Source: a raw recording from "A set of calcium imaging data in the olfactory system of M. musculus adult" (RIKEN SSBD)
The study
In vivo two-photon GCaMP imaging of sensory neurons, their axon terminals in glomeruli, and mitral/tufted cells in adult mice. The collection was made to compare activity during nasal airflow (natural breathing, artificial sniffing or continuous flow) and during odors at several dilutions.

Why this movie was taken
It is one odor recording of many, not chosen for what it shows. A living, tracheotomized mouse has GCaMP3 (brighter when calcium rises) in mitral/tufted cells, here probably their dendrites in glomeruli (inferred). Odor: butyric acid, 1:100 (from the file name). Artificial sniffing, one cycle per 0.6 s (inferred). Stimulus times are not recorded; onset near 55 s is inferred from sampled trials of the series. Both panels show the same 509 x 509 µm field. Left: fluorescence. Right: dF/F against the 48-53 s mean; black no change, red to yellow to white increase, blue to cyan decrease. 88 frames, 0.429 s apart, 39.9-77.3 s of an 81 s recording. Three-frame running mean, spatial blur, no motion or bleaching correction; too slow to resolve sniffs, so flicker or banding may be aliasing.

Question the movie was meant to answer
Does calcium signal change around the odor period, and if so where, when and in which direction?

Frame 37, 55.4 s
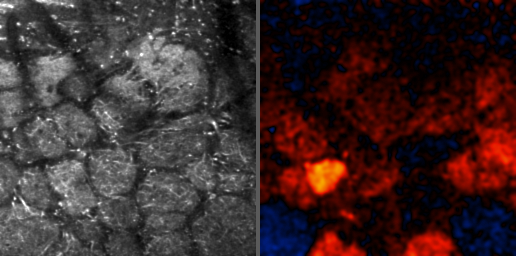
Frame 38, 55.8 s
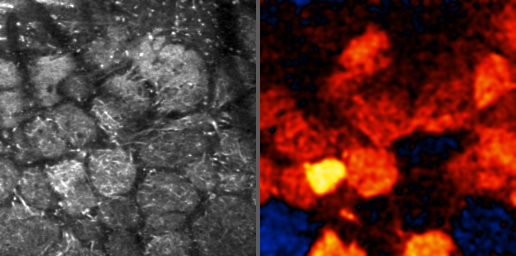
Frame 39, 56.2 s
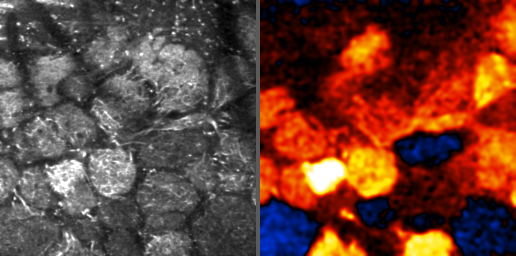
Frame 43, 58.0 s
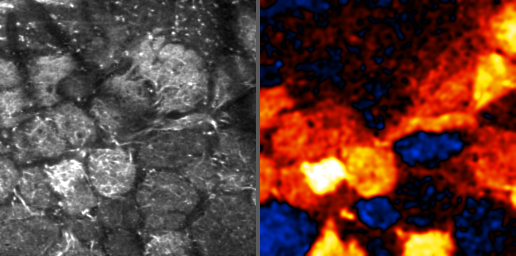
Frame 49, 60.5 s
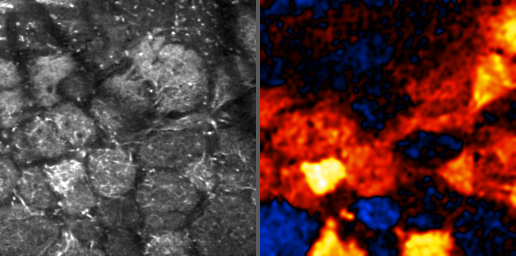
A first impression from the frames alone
Tufts change sign twice: suppressed early in odor, raised late in odor, suppressed again after it. Seen: the glomerulus is below reference at 55.8-61 s with a sharp outline, crosses upward at about 61-62 s, reaches about 20% above reference by 64.8 s, then falls below by 68.7 s and stays low to 77.3 s. From my notes, two repeats also show the upward crossing. Established: suppressed calcium in these cells often accompanies reduced glutamate input in other work. Inference: a single adapting input would not give this order of signs. It suggests an early inhibitory or reduced-drive component, a slowly growing excitatory one, and a late undershoot. The post-odor suppressed area looks taller than the early one, so light from active fibres above may have hidden part of the early suppression.

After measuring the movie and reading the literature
One smell unit dims, brightens, then dims again
In one mouse, the output-cell dendrites of one smell-processing unit gave less calcium signal early in a roughly 12-second odor, more late in the odor, and less again afterwards, in all three repeats examined.

The tests that would name a cause cannot be run here: there is no image of sensory axons or glutamate, no drug, no blank-air trial and no change of odor length. What follows is one glomerulus, in one field, in three of three trials of one odor.

Each glomerulus gathers input from one type of sensory neuron, and its mitral and tufted cell tufts show what it passes on. Here one elongated glomerulus falls to about -16% early in butyric acid, crosses zero at 61.8 s, peaks near +40% at 66.5 s, and from 68.6 s lies below reference, near -21%, to the end. An ellipse drawn on its outline gives -13, +29 and -19%; in the two repeats -9, +36, -16% and -4, +42, -11%. Regions chosen in one trial and tested in another keep the signs in 11 of 12 tests. In a tile survey only 3 of 340 tiles show the sequence in all trials, all within this glomerulus.

Stray fibre light was the main doubt. The fine in-plane texture also goes down, up and down in all three trials. Several measurements weaken the picture without overturning it. The early dip in trial 6 is only about two baseline SDs. Subtracting the full surround change leaves only 5-13% of rise at 66-68 s. The texture measure may be biased negative, since it falls in a glomerulus whose mean stays flat, and slight drift may enlarge the main movie's post-odor texture dip. Sizes are therefore uncertain; the signs are not.

My best reading, about 55%, is fast suppression overtaken by slow, local excitation. A neighbouring glomerulus ramps over the same seconds, while another sinks further, so the rise is not field-wide. Regression does not prove two components: the ramp alone predicts held-out trials at R2 0.61, and adding an adapting neighbour gives only 0.70. A single drive that itself reverses, or inhibition fading locally, remains possible. The reader's argument that one input could not do this excludes simple adaptation only. The late undershoot may be general, because a neighbour excited throughout the odor also undershoots.

Sign-changing output glomeruli are known. The nearest paper opened, PMC8474650, reports polarity change in 18 of 500 measurements, but from slow rise to suppression across pulses. PMC8059884 shows that glutamate input can itself be suppressed or facilitating, and PMC8578712 that receptor block exposes a slow rise. What is left as new is the within-odor order, in one glomerulus. The likely source paper could not be read. Averaging and excerpting could blur timing and hide recovery, but not create these signs. I rate it a real, repeatable new case of a known kind, with cause untested.

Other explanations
(1) About 25%: one input whose drive itself goes down, up, down (axon inhibition then facilitation or rising odor concentration). For: PMC8059884 finds suppressive and slowly facilitating glutamate signals matching tuft calcium; the slow-ramp regressor alone already gives R2 0.61. Against: requires reversal of the drive. Untested. The reader's claim that a single input could not do this is too strong; only simple monotonic adaptation is excluded.
(2) About 12%: inhibition wanes as strongly driven neighbours adapt, unmasking steady excitation. For: r -0.78 to -0.86 with an adapting neighbour, and adding it improves the fit 0.61 to 0.70. Against: alone it predicts poorly (0.17; whole field -0.29), and another suppressed glomerulus deepens. Only a uniform field-wide version is disfavoured; local waning inhibition is not excluded.
(3) About 4%: out-of-focus light makes the rise. For: 1x surround subtraction nearly removes it in the main movie. Against: texture gain rises 13-42% in all three trials; 0.7x subtraction leaves +13 to +21%.
(4) About 2%: motion, bleaching or drift. Against: subpixel shifts, repeat structure, near-zero controls. For: late drift in main may enlarge its post-odor texture dip.
(5) About 2%: opposite-sign regions averaged. 84% of core pixels follow the sequence in all three trials and 97% in at least two; finely intermingled sister dendrites are not excluded.

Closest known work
Nearest: PMC8474650 (opened at passages). Two-photon mitral/tufted glomeruli: 62/500 measurements complex, including 28 on-and-off, 18 with polarity change across pulses (slow rise first, suppression to later pulses), 2 off-increase followed by suppression, 9 suppressed. Same: sign change and slow rise in one glomerulus. Left as new: suppression to excitation inside one sustained odor, then below-reference activity, in one glomerulus, 3 of 3 trials.
PMC8059884 (opened): suppressive, facilitating and biphasic (26/748) glutamate signals; tuft calcium matches. 2-4 s odors; no down-up-down case in passages read.
PMC8578712 (opened): receptor block turned suppression into slow tonic increase. Sign change by drug, not time.
PMC11908152 (opened): suppressed-to-excited switch with rising concentration, not time.
PMC4672005 (opened) and PMC7335155 (opened): adaptation of spiking, and inhibitory sensory responses; no matching sequence in passages read. PMC4585128 (abstract only): habituation with reduced peripheral input.

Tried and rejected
Rejected: out-of-focus light as sole cause; repeated frames, saturation, gross motion; ROI selection as the source of the signs (anatomical ellipse and held-out ROIs); choice of reference window; opposite-sign sub-regions; uniform field-wide fading of inhibition.
Not claimed: a trend across trials 4, 5, 6. Crossing gets earlier and the mean dip shallower, but ellipse texture dips are alike (-19, -18, -17%) and n = 3. Two separable components from regression: gains too small.
Processing: gamma, fixed contrast and unsubtracted offset change sizes, not signs; the 3-frame mean blurs by about 1.3 s and cannot create phases lasting 5 s or more; the excerpt covers 39.9-77.3 s, so recovery after odor is not seen. Aliasing of the 0.6 s sniff could add slow banding, but would not repeat with these odor-locked times and borders (inference).
No searches were left at; PMC8474650 was opened by id instead.

